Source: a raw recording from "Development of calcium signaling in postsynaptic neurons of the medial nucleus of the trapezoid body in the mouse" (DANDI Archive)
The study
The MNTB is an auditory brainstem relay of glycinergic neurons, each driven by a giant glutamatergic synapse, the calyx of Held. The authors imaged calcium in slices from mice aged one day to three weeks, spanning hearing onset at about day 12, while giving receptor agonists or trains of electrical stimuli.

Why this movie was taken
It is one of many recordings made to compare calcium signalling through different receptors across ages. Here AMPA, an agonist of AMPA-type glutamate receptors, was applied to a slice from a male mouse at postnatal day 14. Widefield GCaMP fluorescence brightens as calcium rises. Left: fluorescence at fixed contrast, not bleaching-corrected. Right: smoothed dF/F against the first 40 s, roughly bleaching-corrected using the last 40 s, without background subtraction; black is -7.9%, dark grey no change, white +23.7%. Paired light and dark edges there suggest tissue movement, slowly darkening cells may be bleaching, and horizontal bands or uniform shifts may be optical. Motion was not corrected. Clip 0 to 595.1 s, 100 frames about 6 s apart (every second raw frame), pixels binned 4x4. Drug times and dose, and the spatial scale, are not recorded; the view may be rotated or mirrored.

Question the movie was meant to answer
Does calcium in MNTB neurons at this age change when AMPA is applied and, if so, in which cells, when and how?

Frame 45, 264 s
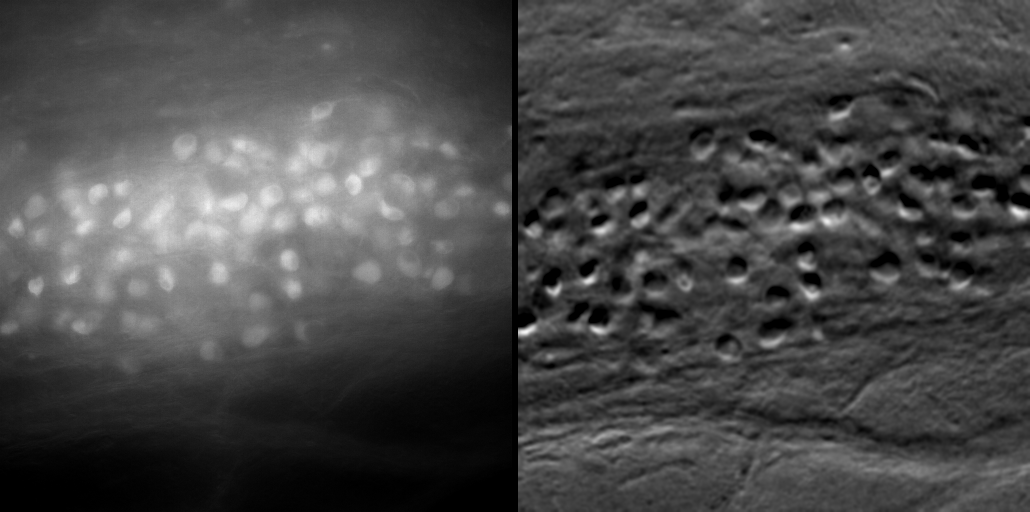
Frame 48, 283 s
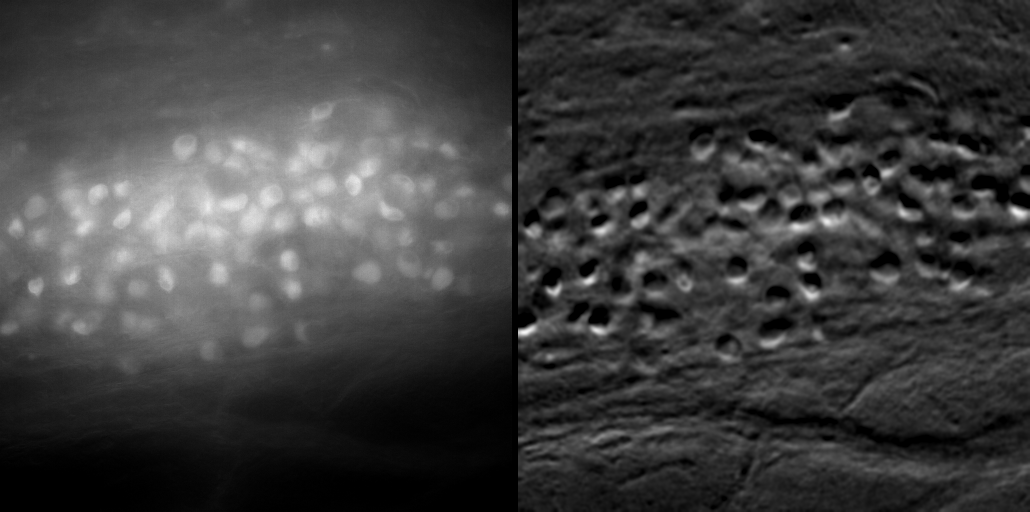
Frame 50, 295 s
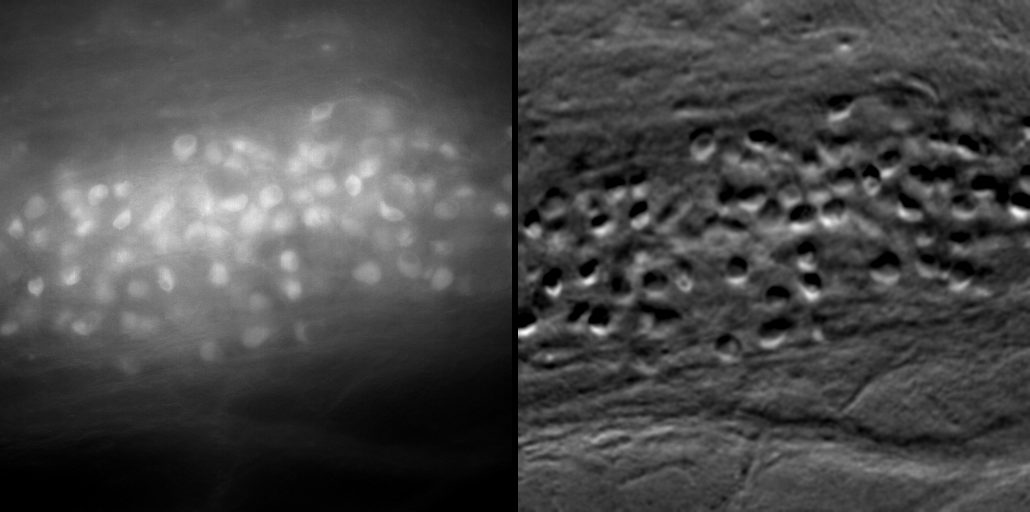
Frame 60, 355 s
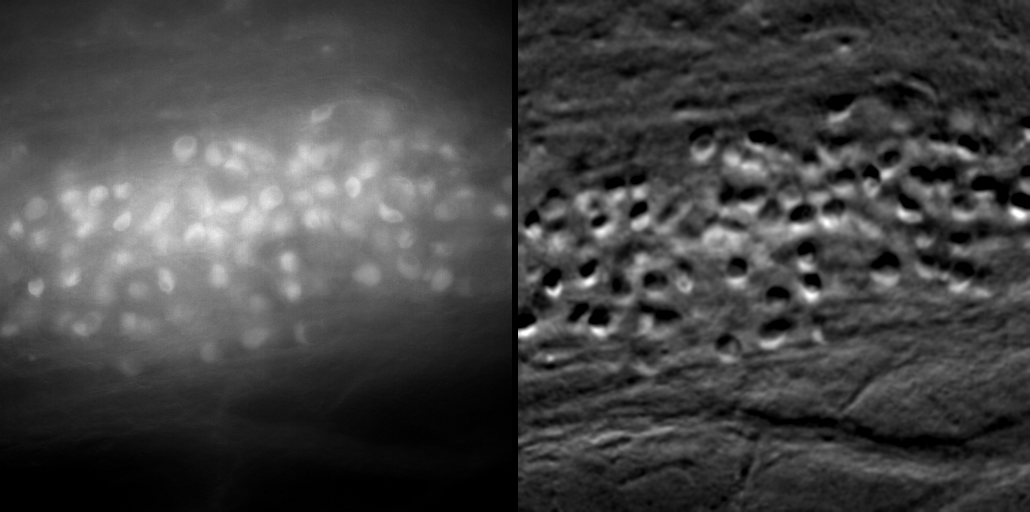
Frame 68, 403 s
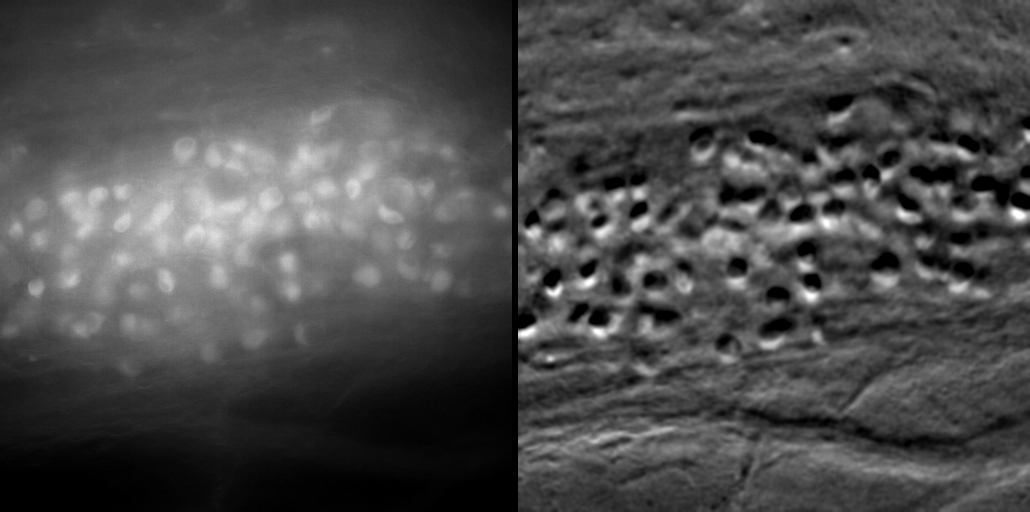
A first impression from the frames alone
Second, staggered phase of single-cell rises minutes after the shared rise. Cells brighten one after another between about 290 and 379 s, most clearly at 313 to 343 s, while drift is even and the flanks dim independently. Some of these cells had also brightened slightly more than their surroundings in the first rise. A late, asynchronous second rise in cells that took part in the first resembles delayed calcium deregulation after glutamate-receptor overload, known in other neurons (established knowledge). Applying that here is inference; bursts, residual AMPA or injury are alternatives.

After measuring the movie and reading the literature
Late, one-by-one calcium humps after AMPA
In a brainstem slice given a glutamate-like drug, ten cell-sized spots brighten at different times between about 300 and 390 seconds, and seven fade at least halfway back, so the events look like delayed cell-by-cell calcium signals more than lasting calcium collapse.

What cannot be tested comes first: there is no vehicle movie, antagonist, drug time, voltage or depth, so neither AMPA as cause nor any mechanism is established.

The observation is real in part. The slice slides 12 pixels in ten minutes and slowly defocuses. After rigid and local registration, ten cell-sized sites brighten one after another, with half-rise at 300-360 s and peaks at 318-390 s. Each peaks 4-9% up while its ring changes by under 2%. Drift is even in this window, rises outnumber falls about four to one, and the same detector finds almost none before the drug and none after 400 s.

Two parts of the description fail. First, it is not a clean second phase. Seven other sites rise at about 190-260 s; three are clear humps and four stay raised and may be focus. Recruitment is spread from 190 to 390 s. Second, shared participation is doubtful. The shared brightening near 150 s is largest in the mostly cell-free top band (7.7% against 1-2% over the cells), and eight of ten late sites show little early excess. Late amplitude tracks early excess, but tracks a pre-drug sham window almost as well.

Repetition is limited. One P7 AMPA slice has 31 returning late humps. The other two P14 AMPA slices give 2, confounded by a long response, and 0; a P8 slice gives 0; the same mouse's NMDA slice gives 2.

Calcium deregulation is a poor fit, though not excluded. Seven of ten humps fall by half within 36-180 s, whereas recovery is rare in cultured cortical neurons. Against me, three sites do not return and three more keep over a third of the hump to the end. I favour reversible delayed excitation of a subset of cells, which is inferred. Slow drug access is the main rival: onset did not follow local sharpness, but sharpness is only a crude measure of depth.

Binning and frame skipping cannot create separately timed humps, but widefield overlap means a site need not be one cell.

The source paper averages 8-12 in-focus cells per slice and calls AMPA responses sustained; the passages read do not mention late staggered events. Fig 2A plots eleven single traces that I could not see. Delayed, staggered agonist responses are known in hippocampal neurons. What is left as new is the same kind of staggering in MNTB, in 2 of 5 AMPA slices, minutes after the shared rise.

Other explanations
Delayed calcium deregulation, about 12%. For: stochastic single-cell timing; 3 of 10 sites stay raised and 3 more keep 34-40% of the hump. Against: 7 of 10 fall by half within 36-180 s, whereas recovery is called rare in culture; no verified first calcium load; the early-late relation also appears in the sham window. The decisive tests (mitochondrial dye, viability, longer recording) cannot be run.
Slow drug access, the late hump being a first response of deeper cells, about 18%. For: 8 of 10 sites have little early excess, and onsets spread continuously from 190 to 390 s. Against: neighbours at x99 and x130 (31 px apart) half-rise 60 s apart, and onset does not follow local sharpness, a crude depth proxy. Depth was not measured.
Focus or motion, about 5% for the whole set, much likelier for the 3 sites that do not return and for the 4 sustained sites at 190-260 s. Against for the rest: rise and return during even drift, few matching falls.
Activity or injury unrelated to AMPA, about 5%: no clear humps before the drug, but no vehicle movie.

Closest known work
PMC12839610 (opened, passages) is nearest: in hippocampal cultures and adult rat slices, domoic acid or depolarisation gives non-simultaneous calcium rises, delayed about 80 s and fluctuating in a subset, tied to early GABA release. Same: agonist-evoked cell-by-cell delay. Differs: region, agonist, cell classes. Left as new: the same kind of staggering in MNTB under AMPA, with humps 150-240 s after the shared rise, in 2 of 5 AMPA slices.
PMC13679670 (opened): same preparation and data; averaged amplitude and area only in the text read.
PMC9313431 (opened, passages): cortical cultures in 100 uM glutamate; stochastic delayed calcium deregulation, recovery rare. Same: staggered onset. Differs: most humps here decay within minutes.
PMC9321180 (abstract only): low-dose AMPA speeds locus coeruleus network rhythms; second-scale, different dose.

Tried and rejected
Wave: no significant correlation of onset with position or distance, n=10. Early size predicting late rise: rho 0.87, but 0.80 in a sham window. Onset set by blur: not significant. Motion: rises counted against falls. Common washout trigger: brightness steps in main fall at 30, 132-144, 258 and 420 s, none marking the humps, though true washout time is unknown. MNTB literature match: none found. Processing: every second raw frame, 4x4 binning, 8-bit gamma display and my 3-frame smoothing can blur or shorten-sample events but cannot by themselves create humps at separate times; widefield projection can mix overlapping cells, so a site is not proof of one cell, and the surround ratio is distorted by bright neighbours. Absolute traces agree. A check was an empty test script.

